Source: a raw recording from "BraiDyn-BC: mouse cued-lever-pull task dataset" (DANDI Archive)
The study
25 water-restricted, head-fixed mice learned over 15 sessions to pull a lever with the right forelimb within 1 s of a tone and hold it for a water drop, during wide-field calcium imaging. The collection was made to relate cortex-wide activity to movement and to behavioural change during learning.

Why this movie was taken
It is a stretch of training day 3 (107 of 140 trials rewarded) in an awake male VGluT1-Cre::Ai162 mouse, 178 days old, not chosen for its content. GCaMP6s in excitatory neurons reports population calcium, not single cells, through the intact skull. Left panel: blue-excited fluorescence, fixed contrast. Right panel: blue minus violet dF/F, brighter = more active, against each pixel's 25th percentile in the clip, -4.4% (black) to +18.4% (white); some blood-flow signal remains on vessels. Olfactory bulbs at top, visual cortex at bottom, left hemisphere on the left. 199 frames, 0-59.4 s, about 0.3 s apart, each averaging 9 raw frames, so faster changes are blurred. Scale not recorded. Tones (0.2 s), each followed by a successful pull: 3.8, 34.4, 42.5 s; water: 4.2, 34.7, 42.7 s. Long pulls: 4.1-5.9, 34.6-36.4, 42.6-44.3 s; many shorter pulls occur without a tone. Licks and body movement were also logged.

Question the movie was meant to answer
Does activity across the dorsal cortex change around tones, lever pulls, licking, water and other movement, and if so where and when?

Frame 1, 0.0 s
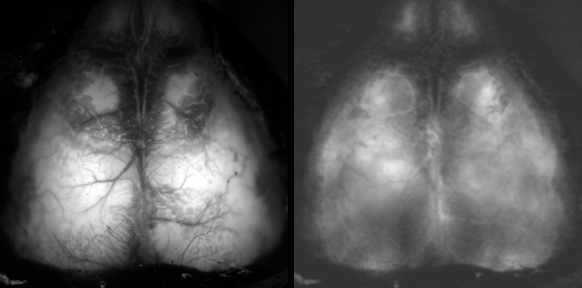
The system is the dorsal cortex of an awake mouse, seen through intact skull from the olfactory bulbs back to visual cortex. Excitatory neurons carry GCaMP6s, which brightens when spiking and synaptic input raise their calcium, so each patch reports the summed activity of many cells and their processes, weighted toward the upper layers (in a similar VGluT1 line, modelled mainly from layer 2/3; PMC7647397). Frontal and motor areas help plan and drive movement, somatosensory areas receive touch and limb feedback, and retrosplenial and visual areas lie behind. Limb pathways largely cross, so a right forelimb pull should engage left sensorimotor cortex most, although in other mice movement and arousal also recruit both hemispheres. The experiment asks how these areas change around tone, pull, licking and water.

Now, 3.8 s before the first tone, the cortex is already active and uneven, and the lever log records an uncued pull at this moment. Both frontal poles are raised, and the left hemisphere has a stronger focus in what is probably limb somatosensory cortex (about 15%, against 10% in its right counterpart), while medial posterior cortex, probably retrosplenial and medial visual, is least raised. That asymmetry fits feedback from the pulling right forelimb, but one frame cannot separate this from spontaneous activity. The bright midline strand follows the large sinus and is probably residual blood-flow signal.

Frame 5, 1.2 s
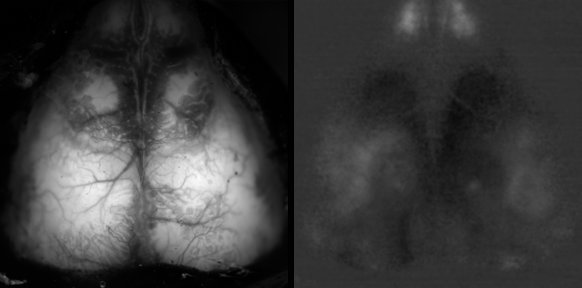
The cortex is shutting down as the uncued pull at 0.0 s ends, and the excitatory population quiets in both hemispheres within about a second. Frontal calcium falls at once, from about 12% to reference by 0.9-1.2 s, while limb cortex holds at 0.3 s and then drops steeply; since GCaMP6s decays slowly, firing probably fell earlier and more abruptly than the signal. Frontal and medial motor areas sink below their resting reference by 1.2 s, while lateral, probably somatosensory, cortex keeps a weak signal on both sides. Posterior right cortex, probably visual, strengthens to about 10% at 0.3-0.6 s before fading too. The shared decline fits the end of a movement or arousal bout, but a spontaneous cortex-wide fluctuation could add to it.

The olfactory bulbs do not fall with cortex: they brighten until 0.9 s and only then begin to ease, so the fall is not a global loss of light. A late response to the same bout, perhaps through sniffing, is possible.

The midline strand vanishes within 0.3 s without a matching image shift. A quick change in the sinus as effort ends could do this; slow blood volume or sideways brain movement explains it less well.

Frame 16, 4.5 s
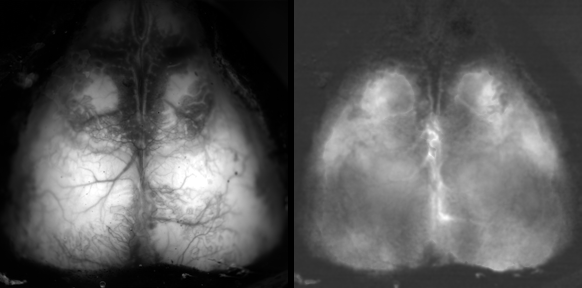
Excitatory neurons switch from a quiet, patchy state to shared activity across both hemispheres around the cued pull. Beforehand, paired medial patches, probably limb somatosensory cortex, sink to the floor of the scale and stay there to 3.9 s. The load sensor is low over 2-4 s (0.3 of average), so the mouse was nearly still. Posterior cortex runs its own sequence: probable right visual cortex flares at 1.8-2.4 s without its left partner, then at 2.7 s both visual areas, retrosplenial cortex and medial motor cortex rise together while the limb patches stay low, and by 3.3 s both visual areas are low. No pull or lick is logged then, so an internal state or visual input must drive this.

At 3.9 s, just after the tone, no broad response is visible; only a right medial posterior patch rises. At 4.2 s, as the pull gets under way and water arrives, nearly all dorsal cortex is raised, and by 4.5 s frontal and anterolateral areas lead on both sides. Licks begin at 4.4 s, after this onset, so licking can add to the response but did not start it; tone, pull and reward cannot be separated. Left bias is still slight.

The olfactory bulbs are below reference before the pull and only near it at 4.5 s, arguing against a global light change. The midline glare follows vessels and returns without a clear image shift.

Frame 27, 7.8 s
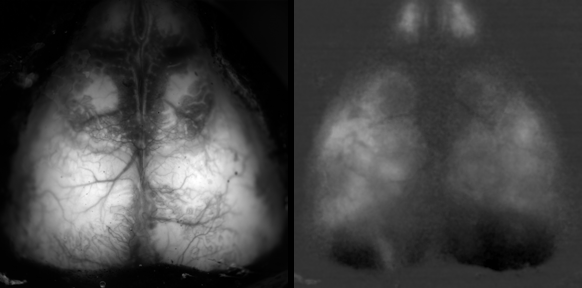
Activity moves from frontal and anterolateral cortex into sensorimotor cortex while the lever is held, then surges again around release and a second, uncued pull. From 5.1 s a compact left medial focus, probably limb somatosensory cortex, stands out over its right counterpart, giving the left bias missing at 4.5 s and fitting touch and limb feedback from the right forelimb. Frontal signal eases by 5.7 s, but both hemispheres climb from 6.0 s and peak at 6.3-6.6 s. The long pull ends at 5.9 s, and a short pull with a lick contact is logged at 6.3-6.5 s. The rise starts just before that pull, so limb return, its preparation or wider body movement could open this second wave, and the new pull and lick probably carry it on; slow GCaMP6s decay alone would not produce a new rise.

The cortex then quiets from front and midline first, leaving lateral, probably somatosensory, cortex weakly raised at 7.8 s. Both probable visual areas fall well below reference, with a sharp anterior border suggesting an area-specific drop in excitatory activity. The fall is about as large in the uncorrected fluorescence, so the blood-flow subtraction does not create it. The olfactory bulbs climb from 4.8 s, peak at 6.9 s and are still raised at 7.8 s, lagging cortex, possibly with sniffing.

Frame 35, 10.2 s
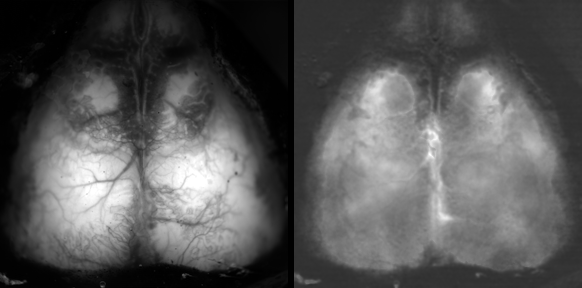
The cortex passes through a quiet state and then switches on across both hemispheres without a tone, around an uncued pull logged at 9.9-10.5 s, so cue and reward are not needed for this pattern. Lateral somatosensory activity fades by 8.7 s, and the paired medial patches, probably limb somatosensory cortex, sink below reference through 9.3 s, as before the cued pull. The load sensor is again low (0.3 of average over 8-10 s), which strengthens the link with stillness and reduced limb feedback. Meanwhile both visual areas recover from their trough and rise above reference by 9.3 s, together this time, so a shared visual or internal drive is more likely than one-eye input.

At 9.6 s, in the last 0.3 s or so before the lever moves, frontal, medial motor, retrosplenial and visual areas are already strong while the limb patches remain dark. This order suggests preparation or command ahead of limb feedback. By 9.9 s excitatory activity is raised nearly everywhere, strongest in frontal cortex, and at 10.2 s the frontal peak eases and the left limb area brightens more than the right, resembling 4.5-5.1 s. No lick contact is logged, so contact licking does not explain the frontal rise. Vessel-shaped midline glare returns with it.

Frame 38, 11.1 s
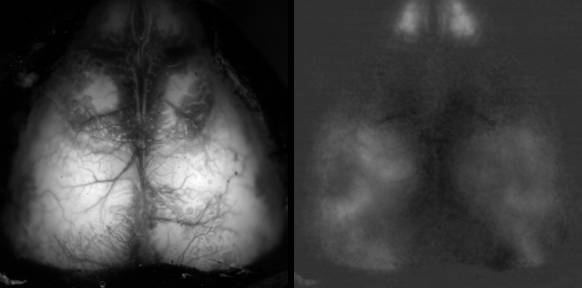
The uncued bout ends in the same order as the cued one: excitatory activity moves back from frontal into sensorimotor cortex, then collapses once the lever is released at 10.5 s. At 10.5 s the paired limb areas strengthen while frontal cortex is still raised. Frontal signal then drops sharply by 10.8 s and reaches about reference by 11.1 s, with midline motor and retrosplenial cortex falling below it.

The left limb focus outlasts its right counterpart, joined by a left posterolateral band, possibly whisker or trunk somatosensory cortex. With a pull logged at 9.9-10.5 s, this repeated left bias supports right-forelimb feedback, with whisker or body movement adding to it. No second surge like that at 6.6 s appears, and here no second pull follows. Frontal branch vessels darken from 10.8 s, so delayed blood-volume change may deepen the fall.

The olfactory bulbs climb steadily as cortex fades, reaching their peak about a second after the cortical one. This is the third such delay, suggesting a late response to each bout, perhaps through sniffing.

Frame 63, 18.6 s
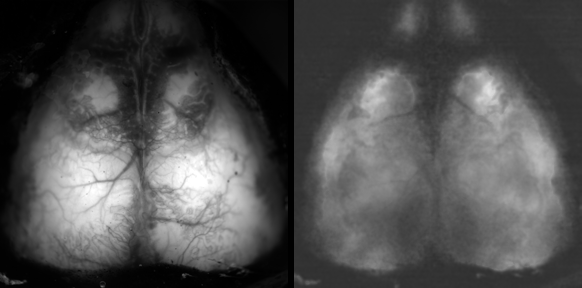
Excitatory cortex goes through two further bouts with no tone, water or lick contact, each around a logged uncued pull (13.8-14.5 and 17.9-18.4 s). After a shared trough at 12.0-12.3 s, the visual areas, retrosplenial cortex and a medial motor strip rise together at 13.2-13.5 s, just before the first pull, while the paired limb patches stay at the floor of the scale and body load is low. This looks like an internal state shared by midline and visual networks during low limb input; the image shift then is only about 0.1 pixel.

During the pull the pattern reverses: frontal and sensorimotor cortex are raised on both sides by 14.4-15.0 s and visual cortex is low. A second wave follows at 15.6 s, after release, in both limb patches and both visual areas; body load over 14-16 s is 2.4 times average, so whole-body movement is likely. Activity falls to another trough, deepest at 16.8 s.

At 18.0 s both frontal areas flare to about 18% while limb and visual cortex are barely raised. By 18.6 s activity has spread over the whole cortex without left bias, although this was a right-forelimb pull, so a missing left bias does not rule out a pull.

The olfactory bulbs rise with each bout but peak later, at 15.6 s after the sensorimotor peak at 14.7 s.

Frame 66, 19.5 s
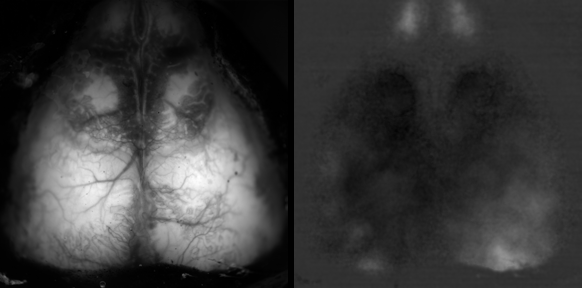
The widespread bout collapses within 0.9 s after the lever is released at 18.4 s, and excitatory activity drains from front to back. Frontal and anterolateral cortex, the strongest areas at 18.6 s, are already much weaker by 18.9 s and below reference by 19.5 s. A right medial motor patch and lateral somatosensory cortex on both sides hold on until 19.2 s before fading. No left limb focus outlasts the rest, unlike after the cued pull and the pull at 10 s. The lever log still records a pull, so the left limb focus is not a necessary mark of one; it may need a longer hold or stronger limb feedback. The deep final undershoot may include delayed blood-volume change.

Right visual cortex does not follow: as its surroundings fade, a focus near its posterior edge sharpens at 19.5 s, with only a small left counterpart. This resembles its earlier one-sided flares and suggests left-eye input or spontaneous activity local to that hemisphere. It also differs from 7.8 s, when both visual areas were suppressed after movement, so that suppression is not a fixed sequel.

The olfactory bulbs brighten to a peak at 18.9 s and stay raised while cortex falls, again lagging the bout.

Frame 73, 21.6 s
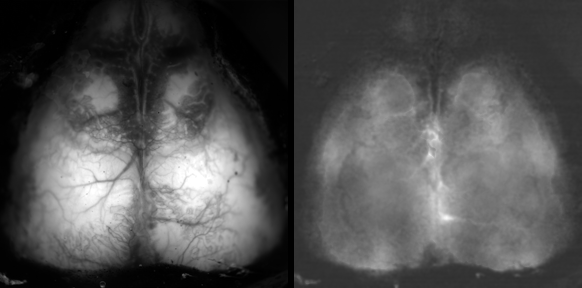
Excitatory cortex sinks into another deep trough, then switches on across both hemispheres without a tone, around an uncued pull that starts at 21.3 s. At 19.8 s nearly all areas are below reference. The midline recovers first, leaving the paired limb somatosensory patches sharply low from 20.1 to 21.0 s, as before the earlier pulls, which fits stillness with little limb feedback.

Retrosplenial cortex is slightly raised on both sides by 20.7-21.0 s, before the lever moves, and clearly so at 21.3 s, as the pull begins, while the limb patches still lag. This diffuse rise precedes the strong vessel glare, so it is probably neural; it may reflect an internal state change or arousal before movement. By 21.6 s frontal and lateral areas have joined without clear left bias, although this is a right-forelimb pull. No lick contact is logged before 21.8 s, so contact licking did not start the bout.

Visual cortex drops at 20.1 s, flares at 20.4 s, more on the right but with a left partner, then falls again, so one-eye input alone is unlikely. The olfactory bulbs fade to slightly below reference by 21.0 s, before cortex rises.

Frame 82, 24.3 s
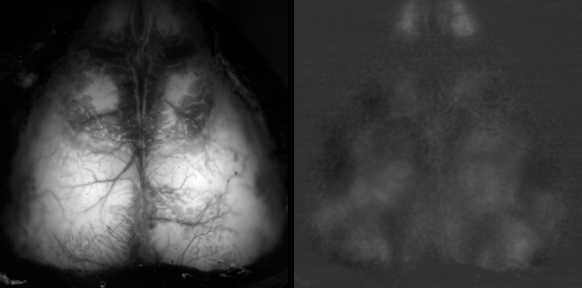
Excitatory activity moves from the retrosplenial-led onset into limb and neighbouring sensorimotor cortex and outlasts the pull, which ends at 21.9 s, making this a strong, prolonged uncued bout. Both hemispheres are intensely active from 22.2 to 22.8 s, while retrosplenial cortex, which led the rise, is left comparatively weak. Left bias is slight, and body load over 22-24 s is 1.5 times average, so a general body movement that follows the pull fits better than the forelimb alone.

Activity then shifts backward and outward. A posterolateral band, possibly whisker or trunk somatosensory or nearby association cortex, brightens on the right by 22.8 s and on both sides by 23.1-23.4 s, as anterolateral frontal cortex falls. Retrosplenial and visual cortex rise again with it at 23.1 s. The olfactory bulbs are raised by 22.2 s, peak at 23.1 s and outlast the cortical bout, so sniffing with whisking is plausible.

Most cortex collapses between 23.4 and 24.0 s. Frontal areas sink below reference while the limb patches and the left posterolateral band fade last. Lateral right visual cortex dips at 24.0 s, then rebounds locally by 24.3 s, again separating visual activity from the sensorimotor decline.

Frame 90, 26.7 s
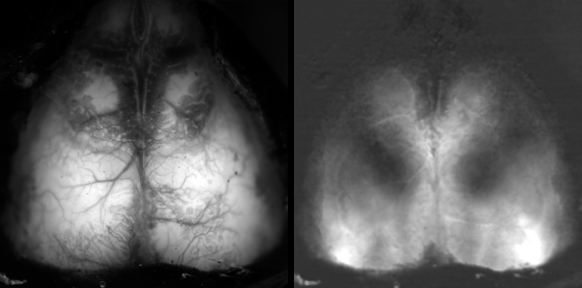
The excitatory cortex goes from a brief frontal bout, through a trough, into a strong state led by visual and midline areas. Right visual cortex flares at 24.6-24.9 s with a much smaller left partner, extending its one-sided pattern. Frontal and anterolateral areas rise on both sides to about 10% at 24.9 s and are near reference by 25.5 s. A very short uncued pull is logged at 24.9 s with no lick contact, and the limb patches barely change, so a brief movement engages frontal cortex without the usual sensorimotor wave.

After a dim 25.8-26.1 s, both lateral visual areas, retrosplenial cortex and medial motor cortex are intensely active by 26.4 s, just before the next pull at 26.7 s, while limb patches stay near reference and cortex just in front and lateral to them is below it. This repeats the 13.5 s pattern more strongly, supporting a shared internal state before movement; common visual input remains possible. A slight displacement, about 0.1 pixel, sharpens the vessel edges but cannot explain such broad bilateral activity.

By 26.7 s, as the pull begins, the activity has spread into frontal and lateral cortex, leaving the limb patches weaker than their surroundings, as in the retrosplenial-led onset at 21.3 s. The olfactory bulbs, faded since 24.6 s, do not join.

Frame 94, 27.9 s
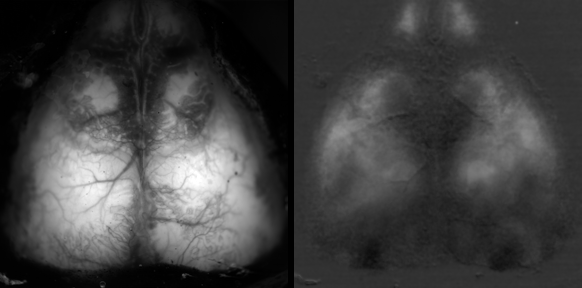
The cortex reverses from a visual and midline state to a sensorimotor one within about a second, during and after an uncued pull at 26.7-27.1 s with a lick contact at 26.8 s. At 27.0 s the limb somatosensory patches recover almost to the level of their surroundings while the visual peak subsides, faster than GCaMP6s usually decays, so displacement or blood signal may have exaggerated that peak. Frontal and lateral cortex lead at 27.3 s, with both visual areas briefly rising again. The midline motor and retrosplenial areas then fall to about reference by 27.6 s and below it by 27.9 s, leaving the limb patches and lateral cortex active. This order fits an internal state giving way to movement with limb and orofacial feedback.

The right limb focus stays stronger than the left through 27.9 s, the opposite of the cued pull. It was already the stronger side from about 25 s, before this pull, so the asymmetry is not specific to the movement; a short right-forelimb pull did not overturn it. Both visual areas now hold focal troughs, as at 7.8 s, suggesting that suppression often, though not always, follows such bouts. The olfactory bulbs climb from 27.0 s and stay high, perhaps with sniffing.

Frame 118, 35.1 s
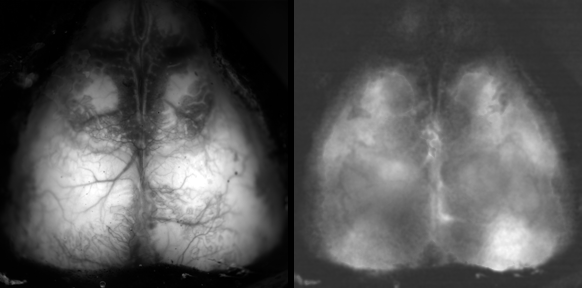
The cortex goes through one more uncued pull cycle, then shows activity without any logged movement before the second cued pull. After a trough at 28.8-29.1 s, deepest in right posterior cortex, left visual and retrosplenial cortex rise from 29.7 s, and both visual areas are raised at 30.3 s as a short pull begins, with a lick at 30.4 s. Sensorimotor cortex peaks on both sides at 30.6-31.2 s and has collapsed by 32.7 s.

At 33.3 s both frontal areas flare to about 10%, alone, with no pull, lick or tone, and with body load over 32-34 s at its lowest (0.1 of average). Visual cortex follows at 33.6-34.2 s, left first, still before the 34.4 s tone. Frontal and visual activity therefore do not require measured movement; expectation, arousal, eye movement or a small face movement are possible. Because the left side leads, left-eye input cannot explain all visual flares. The limb patches stay near reference, so stillness does not always bring their deep trough.

At 35.1 s, 0.5 s into the pull and 0.4 s after water, frontal and anterolateral cortex are raised bilaterally, and a compact left limb focus exceeds its right counterpart. This repeats the first pull and strengthens the case for right-forelimb feedback, with licking logged from 34.8 s. Right visual cortex stays intense, partly carried over. The olfactory bulbs, low at 30.3 and 33.9 s and peaking at 31.8 s, follow the sensorimotor phase with a delay.

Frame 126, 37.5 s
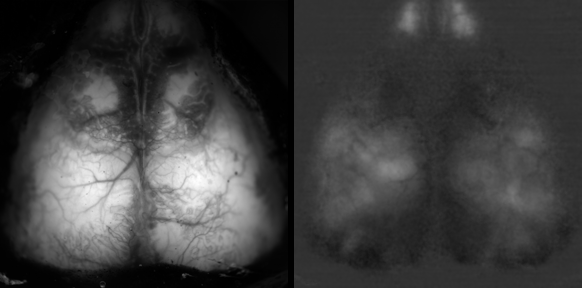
Activity shifts from the movement-onset pattern into limb and lateral sensorimotor cortex while the lever is held, then collapses after release at 36.4 s. The left limb focus strengthens through 36.3 s and remains the clearest medial patch at 37.5 s. Its right counterpart also rises, but less. This second cued repeat supports sustained touch and limb feedback from the right forelimb on top of a bilateral response to licking, posture or arousal.

Frontal cortex stays raised through the hold, even after the logged licks end at 35.9 s, eases by 36.6 s and is about at reference by 37.5 s, while posterolateral sensory bands linger. No second surge follows release, unlike at 6.6 s. That wave came with a second short pull and lick, and none is logged here, so release alone does not explain it.

Right visual cortex fades sharply between 35.4 and 36.0 s, and by 37.5 s parts of posterior cortex on both sides are below reference, perhaps deepened by delayed blood volume. The olfactory bulbs climb from 35.4 s, peak at 36.9 s and outlast the cortical bout, possibly reflecting sniffing.

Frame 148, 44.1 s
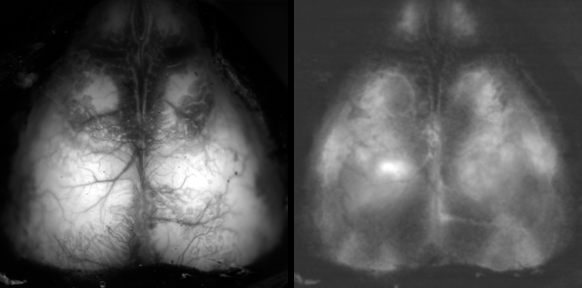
The third cued pull gives the clearest sequence yet: excitatory activity starts in frontal and anterolateral cortex, then concentrates in left limb somatosensory cortex during the hold. An uncued bout comes first. At 39.0 s right visual cortex jumps to about 18%, with only a small left focus, as a short pull begins (39.1-39.3 s); by 39.6-40.2 s sensorimotor cortex is raised on both sides, the left limb patch most, and posterolateral bands remain at 40.8 s. By 42.0 s, before the tone, cortex is in a deep trough, darkest in the limb patches and right visual cortex, so the visual activity preceding the second pull is not a requirement.

At 42.9 s, 0.3 s into the pull and 0.2 s after water, frontal areas are strong on both sides while the limb patches show no clear focus. Frontal cortex peaks at 43.2 s; by 44.1 s, still before release, the left limb focus is intense (about 16%) and its right counterpart weaker and more diffuse (about 11%). The same indicator reports both regions, so slow GCaMP6s kinetics alone are unlikely to explain the delay; accumulating right-forelimb feedback probably does. Licks are logged from 42.9 to 44.2 s, so the sustained bilateral frontal activity may partly reflect licking. The olfactory bulbs rise only late, as in the earlier pulls.

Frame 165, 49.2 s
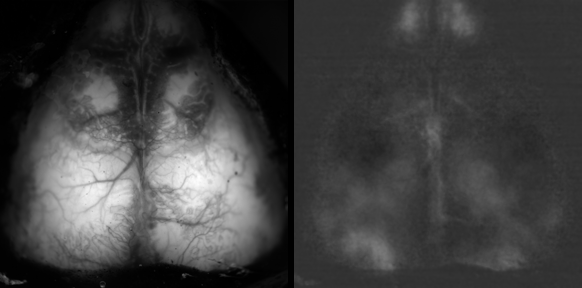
Excitatory activity outlasts the third cued pull, spreads to the right hemisphere, and then returns around uncued pulls before collapsing. The left limb focus peaks at 44.7 s, 0.4 s after release, and is still visible at 45.9 s. Slow GCaMP6s decay may prolong it, but right sensorimotor cortex brightens over the same period, so new activity is also present. Body load is 2.0 times average over 44-46 s, so limb return or a whole-body adjustment engaging both sides is likely.

After a partial lull at 46.5 s, lateral and sensorimotor cortex rise again on both sides and frontal cortex more weakly by 47.4-47.7 s, during a pull logged at 46.8-47.5 s with one lick contact at 46.9 s and followed by a tap at 48.0 s. The left limb patch is only slightly stronger than the right, so an uncued pull of this length need not give the compact focus of the rewarded holds. By 48.3 s frontal signal has faded while sensorimotor cortex persists, repeating the earlier front-to-back order.

Most cortex is quiet by 49.2 s, darkest in anterolateral cortex, and the limb patches remain slightly raised, so limb areas do not always fall lowest. Both visual areas stay at or above reference almost throughout, showing again that visual suppression need not follow movement. The olfactory bulbs peak twice, at 45.6 and 48.3 s, each after the cortical peak.

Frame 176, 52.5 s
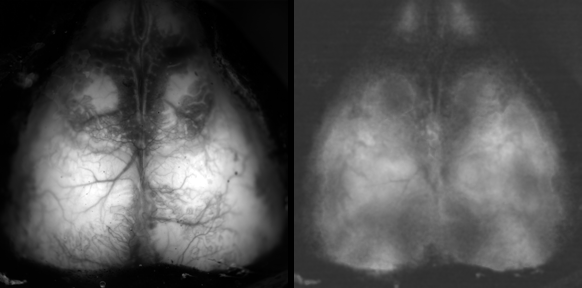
Excitatory cortex runs two uncued bouts about 2 s apart, each at a logged pull with a lick contact (49.8-50.2 and 51.9-52.6 s), so neither tone nor water is needed for this rhythm. At 49.8 s most of dorsal cortex starts to rise on both sides, frontal areas least. By 50.4 s activity is concentrated in sensorimotor cortex, with a compact left limb focus that outlasts the frontal signal, which falls slightly below reference by 51.0 s. This left bias fits right-forelimb feedback, with the broader right-sided activity reflecting posture or wider movement.

The second bout begins at 51.9 s while the limb patches are still raised, so a deep limb trough is not required beforehand. By 52.5 s both hemispheres are strongly active; anterolateral cortex is equal on the two sides, but the left limb patch again exceeds the right (about 12% against 9.5%), fitting another pull within wider movement. Vessel glare is strongest at both onsets with almost no image shift, so a change in the vessels themselves is more likely than brain displacement.

Part of left visual cortex falls below reference by 49.8 s; both visual areas rise with each bout. The olfactory bulbs dip at each onset and recover after it.

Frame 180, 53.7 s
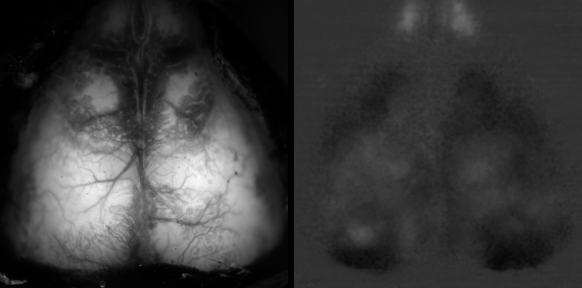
The uncued bout ends after the lever is released at 52.6 s, as excitatory activity drains from frontal into sensorimotor and posterolateral cortex, then collapses within about a second. At 52.8 s lateral sensorimotor cortex and the posterolateral bands, possibly whisker or trunk areas, are intense on both sides while frontal signal is already easing. Frontal cortex is near reference by 53.1 s and below it by 53.4 s. The left limb patch, stronger during the pull, loses its lead, and at 53.7 s both patches remain faintly and about equally raised, so the limb bias does not outlast the movement here.

Visual cortex then splits internally. The left side forms a trough at 53.4 s, before the right. By 53.7 s both posterior margins are deeply low, yet a compact left focus brightens just in front of its trough, with only a faint right counterpart. A new rise during the decline implies local firing, perhaps from a patch of visual input or spontaneous activity, while delayed blood volume may deepen the troughs. The olfactory bulbs peak at 53.1 s and are still raised at 53.7 s though falling, again lagging cortex, possibly with continued sniffing.

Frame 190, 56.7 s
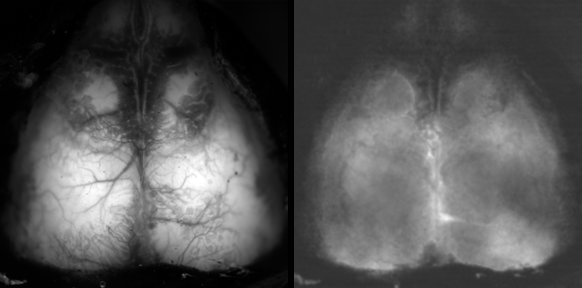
The excitatory cortex rebuilds activity from visual areas through the midline to nearly the whole surface, with no tone or water, ahead of and into an uncued pull that starts at 56.6 s. Frontal cortex recovers modestly on both sides by 54.3 s, while lateral, probably somatosensory, cortex is low. Left visual cortex rises unevenly and is strong by 55.2 s; the right then has only a lateral focus beside a medial trough, but both sides are intense by 55.8 s. This staggered recruitment suggests local starts drawn into a shared state, from internal drive or visual input. No pull or lick is logged and body load over 54-56 s is half of average, so gross movement is not driving it.

Retrosplenial and medial motor cortex join by 56.1 s, still before the lever moves. The limb patches stay darker than their surroundings but at or slightly above reference, and the lowest cortex is a band lateral to them. These changes precede the strong vessel glare, so the visual-midline pattern seen at 26.4 s is more probably neural than I allowed.

By 56.7 s, as the pull begins, frontal, lateral and limb areas have all risen, without a compact left focus yet. The olfactory bulbs fade by 54.6 s and recover only slightly at the end.

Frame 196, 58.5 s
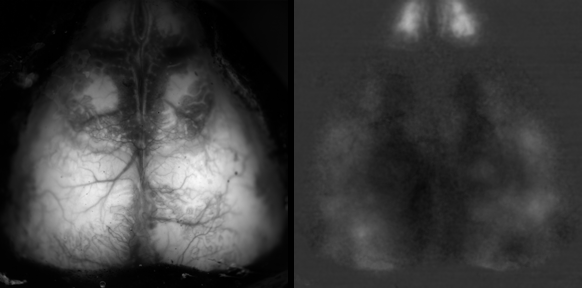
Excitatory cortex completes the uncued bout by moving from visual and midline areas into sensorimotor cortex, then collapses from the midline outward after the pull ends at 57.3 s. Both visual areas and lateral cortex are intense at 57.0 s. Retrosplenial and midline motor cortex fade from 57.3 s, while frontal and lateral areas stay strong on both sides through 57.6 s. The left limb patch is brighter than its right counterpart from 57.0 to 57.9 s (about 11% against 7.5% at first), which fits feedback from the logged right-forelimb pull within wider movement. No lick contact is logged, so contact licking is not needed for the strong frontal and lateral activity.

Most activity drops sharply between 57.9 and 58.2 s, with retrosplenial cortex lowest. Frontal cortex falls along with sensorimotor cortex, so the front-to-back order is not fixed. At 58.5 s weak lateral and posterolateral activity remains, and both limb patches are below reference, the left more deeply, so its bias reverses once the pull is over; blood volume may deepen the medial trough.

The olfactory bulbs climb from 57.3 s and stay intense as cortex collapses, again following the bout with a delay.

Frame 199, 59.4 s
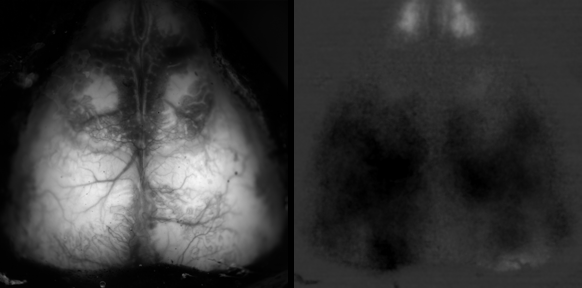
Excitatory cortex finishes its collapse and enters the quiet state that has preceded several earlier bouts. Lateral and posterolateral activity, the last remnant at 58.5 s, is mostly gone by 58.8 s, and by 59.1 s most of both hemispheres is below reference. The lowest point then changes place: left retrosplenial cortex stays slightly low and the right recovers toward reference, while the paired limb somatosensory patches sink to become the darkest areas by 59.4 s, reaching the floor of the scale on the left. No pull or lick is logged and body load is half of average, so reduced local firing with little limb feedback, probably stillness, fits; part of the depth may come from the blood-flow correction, but the uncorrected fluorescence falls too.

A left visual focus weakens from 58.8 s and a sharp trough forms just medial to it, without an equal right partner. The thin bright strip at the right posterior margin may be an edge displacement. Right frontal cortex rises slightly by 59.4 s, too little to call a new bout. The olfactory bulbs ease only at the end, again lagging cortex.

